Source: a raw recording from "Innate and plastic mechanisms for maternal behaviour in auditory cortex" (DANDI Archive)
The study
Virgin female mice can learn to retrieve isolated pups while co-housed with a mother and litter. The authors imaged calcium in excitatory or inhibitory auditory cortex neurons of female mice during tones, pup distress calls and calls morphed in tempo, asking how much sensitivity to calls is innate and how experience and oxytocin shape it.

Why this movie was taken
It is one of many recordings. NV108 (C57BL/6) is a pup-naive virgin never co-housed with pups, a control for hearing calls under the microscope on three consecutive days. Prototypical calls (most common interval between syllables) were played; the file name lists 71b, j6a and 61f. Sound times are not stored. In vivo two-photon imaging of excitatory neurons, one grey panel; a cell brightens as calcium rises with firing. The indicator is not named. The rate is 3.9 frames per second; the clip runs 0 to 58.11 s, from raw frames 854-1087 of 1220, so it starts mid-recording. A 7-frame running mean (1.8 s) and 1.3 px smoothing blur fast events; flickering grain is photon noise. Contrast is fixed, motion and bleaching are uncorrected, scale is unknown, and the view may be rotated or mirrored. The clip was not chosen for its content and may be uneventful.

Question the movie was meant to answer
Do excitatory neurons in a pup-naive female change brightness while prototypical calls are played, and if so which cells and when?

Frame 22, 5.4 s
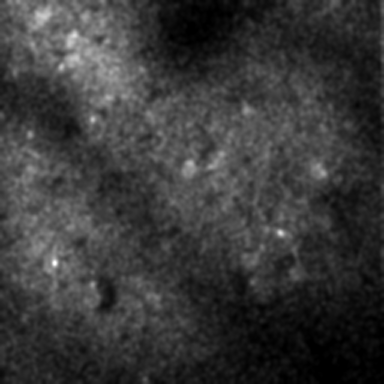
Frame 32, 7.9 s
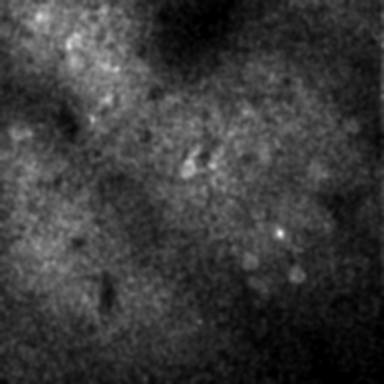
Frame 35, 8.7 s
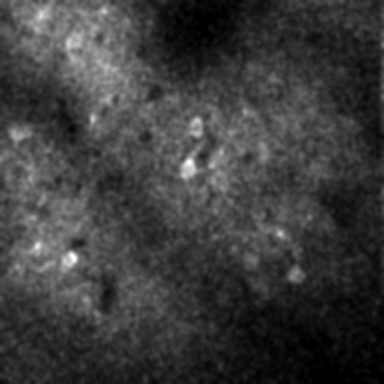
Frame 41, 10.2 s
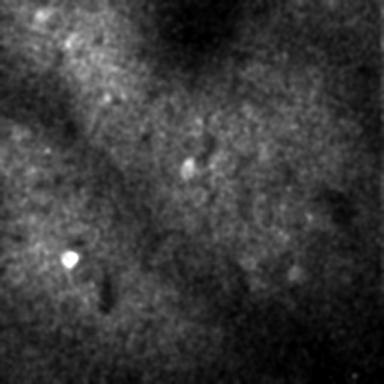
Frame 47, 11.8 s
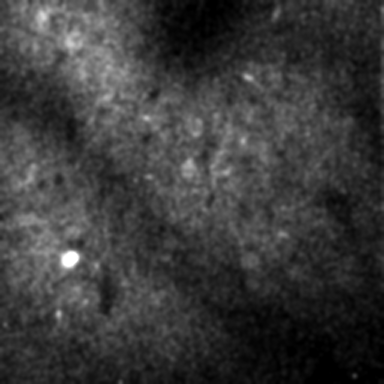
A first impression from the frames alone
Distributed volley of about a dozen sites near 8 s, with a single cell carried into a much longer response. Seen: somata and neurites far apart pass half-rise between about 7.2 and 8.5 s, and neuropil brightens slightly. Most decay by 10-11 s, but the lower-left soma clips from about 9.2 to 13 s. Known: cortical sound responses are usually sparse and brief. Inference: a common trigger (call, spontaneous network event, arousal or movement) followed by cell-specific persistent firing. It is the only broad somatic recruitment in the clip, so it is the best candidate for a call response in this naive animal, but nothing here shows it was evoked.

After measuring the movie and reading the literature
Scattered brain cells brighten together, probably not call-driven
In one clip of the hearing cortex of a mouse that had never met pups, at least seven well-separated spots brightened within about a second and a half, beyond what chance usually gives, but nothing ties the burst to the pup calls and it looks like ordinary background activity.

The decisive tests cannot be run here: sound times, behaviour and the full unaveraged recording are missing. What triggered the event is therefore untested.

What is seen is a real but more modest version of the claim. From about 7.3 to 8.8 s, scattered excitatory somata and processes brighten together: left-edge and lower-right somata, then the ring-shaped soma, the lower-left point, the mid-tissue cell and the lower-left soma. The automatic count was 12 of 83 sites (P=0.0015), but this counted some cells twice. With peaks at least 30 px apart it is 7 of 44 (P=0.03-0.04), and a cluster at 11-12 s is as large, 8 of 44 (P=0.004-0.007). The volley is therefore not the only broad recruitment in the clip. Diffuse brightening is 6.1%, less than at 27 or 52 s. Displacement is at most 0.3 px, so motion is not the cause. Averaging over 1.8 s can compress separate onsets into one apparent volley, but cannot create the brightening.

The long response belongs to the cell, not to the volley: the lower-left soma saturates again at 27 s, and another soma that was silent at 8 s gives three long events.

Is it a call response? I inferred a 40-frame (10.24 s) presentation cycle. Recording lengths fit it, experienced mouse EV30 rises at 6 of 6 ticks, and four of six movies independently choose the same phase, 0-2 (three with P<0.05 after correction). This clip does not: its best phase is 17 (P=0.23), neuropil rises at 1 of 5 tested ticks, and locking is absent (P=0.81). The volley follows the inferred 5.9 s tick by 1.4-2.9 s. A half-sized EV30 response would have been detected, a quarter-sized one would not. The other NV108 day-2 clip is also unlocked, so either this mouse hardly responds that day or the clock does not apply to its files.

Repetition is weak. Only 2 of 12 volley sites recur together, at 52.7 s (P=0.24 for the set). Elsewhere NV119 shows comparable clusters in 3 of 4 settings; the remaining four movies do so in 0 or 1.

I favour spontaneous or arousal-linked activity (about 0.70), with chance coincidence a live rival (0.09). Ongoing ensembles of variable size in mouse A1 are already described (PMC6737089), and whisking modulates such cells (PMC13326863). Nothing new is demonstrated. The source paper could not be opened; only its record was read. Folding all 1220 raw frames at 40 frames would test the call reading.

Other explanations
1. Call-onset response: about 0.08. For: calls were played. Against: late against the inferred tick and 1 of 5 tested ticks positive, that one being the 26.4 s rise of two other bright somata, not this volley.
2. Late, call-offset or single-call-file response: about 0.10. For: the 1.4-2.9 s lag and three named call files. Against: no recurrence of the set (P=0.24); call durations and order unavailable.
3. Arousal or whisking-linked event: not separable from the favoured reading and part of its 0.70. For: whisking modulates a subset of excitatory auditory cortex neurons (PMC13326863). Untested here.
4. Chance overlap of independent transients: about 0.09. For: merged P is only 0.03-0.04 and the finding was chosen by eye. Against: P=0.0015 unmerged.
5. Motion, focus, splice or display artefact: about 0.03. Against: under 0.4 px shifts, cell-shaped changes with different times.
Processing: the 7-frame mean could blur separate events up to 1.8 s apart into an apparent volley and erases onset order at finer scale, but cannot create somatic rises of 78-190%; the null used the same averaged traces. Spatial smoothing and one cell's several points inflate site counts (12 to 7 on merging). Fixed contrast clips the long cell, so its plateau shape is not measured. The clip is 234 of 1220 frames, so rarity is not known.

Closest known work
Nearest: PMC6737089 (opened, passages): two-photon imaging of pyramidal cells in mouse A1; ongoing ensembles without sound vary widely in size and follow avalanche statistics, with heavy-tailed positive correlations. Same: scattered excitatory cells coactive without demonstrated sound. Differs: 30 Hz, known sound times, many cells. What is left as new: nothing demonstrated; only an unprovoked example in a pup-naive female during a call session.
PMC13326863 (opened): excitatory A1/AAF neurons modulated by spontaneous whisking; possible trigger, but behaviour was filmed there.
PMC8186908 (opened): all-or-none evoked population responses in mouse auditory cortex; same: broad response with failures; differs: evoked, population-level, with slice work.
PMC7459331 (opened): prolonged bursts of sparse L2/3 cells to trained sounds, largely absent in untrained mice; here an untrained cell has two long events with no shown locking.
PMC8387235 (opened): same field of study, responses to calls increase in co-housed virgins; no naive two-photon volley in the passages read.
PMC8376248, PMC12685297, PMC12866753: seen in searches, not opened.

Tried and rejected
Frame registration and duplicate test found no artefact. Whole-volley template score in the same movie is circular and was not used. Fitted onset times hit grid limits for some sites; half-rises used instead. The main movie's best global period is 52 frames, not 40. The fixed-window combined clock test (none of 20,000 shifts as large for three naive clips; P=0.001 with all five) was chosen after seeing folds, so the window-free test of a check replaces it. The 4-of-5 repetition count of a check was dropped after a check. Left-edge/lower-right correlation after the volley is 0.59 (shift p=0.012) but comes mainly from the 52 s event. Merging keeps the strongest peak per 30 px and may drop genuine members, so 7 is conservative; the automatic scoring also underrates the long lower-left soma because its own spread is large.

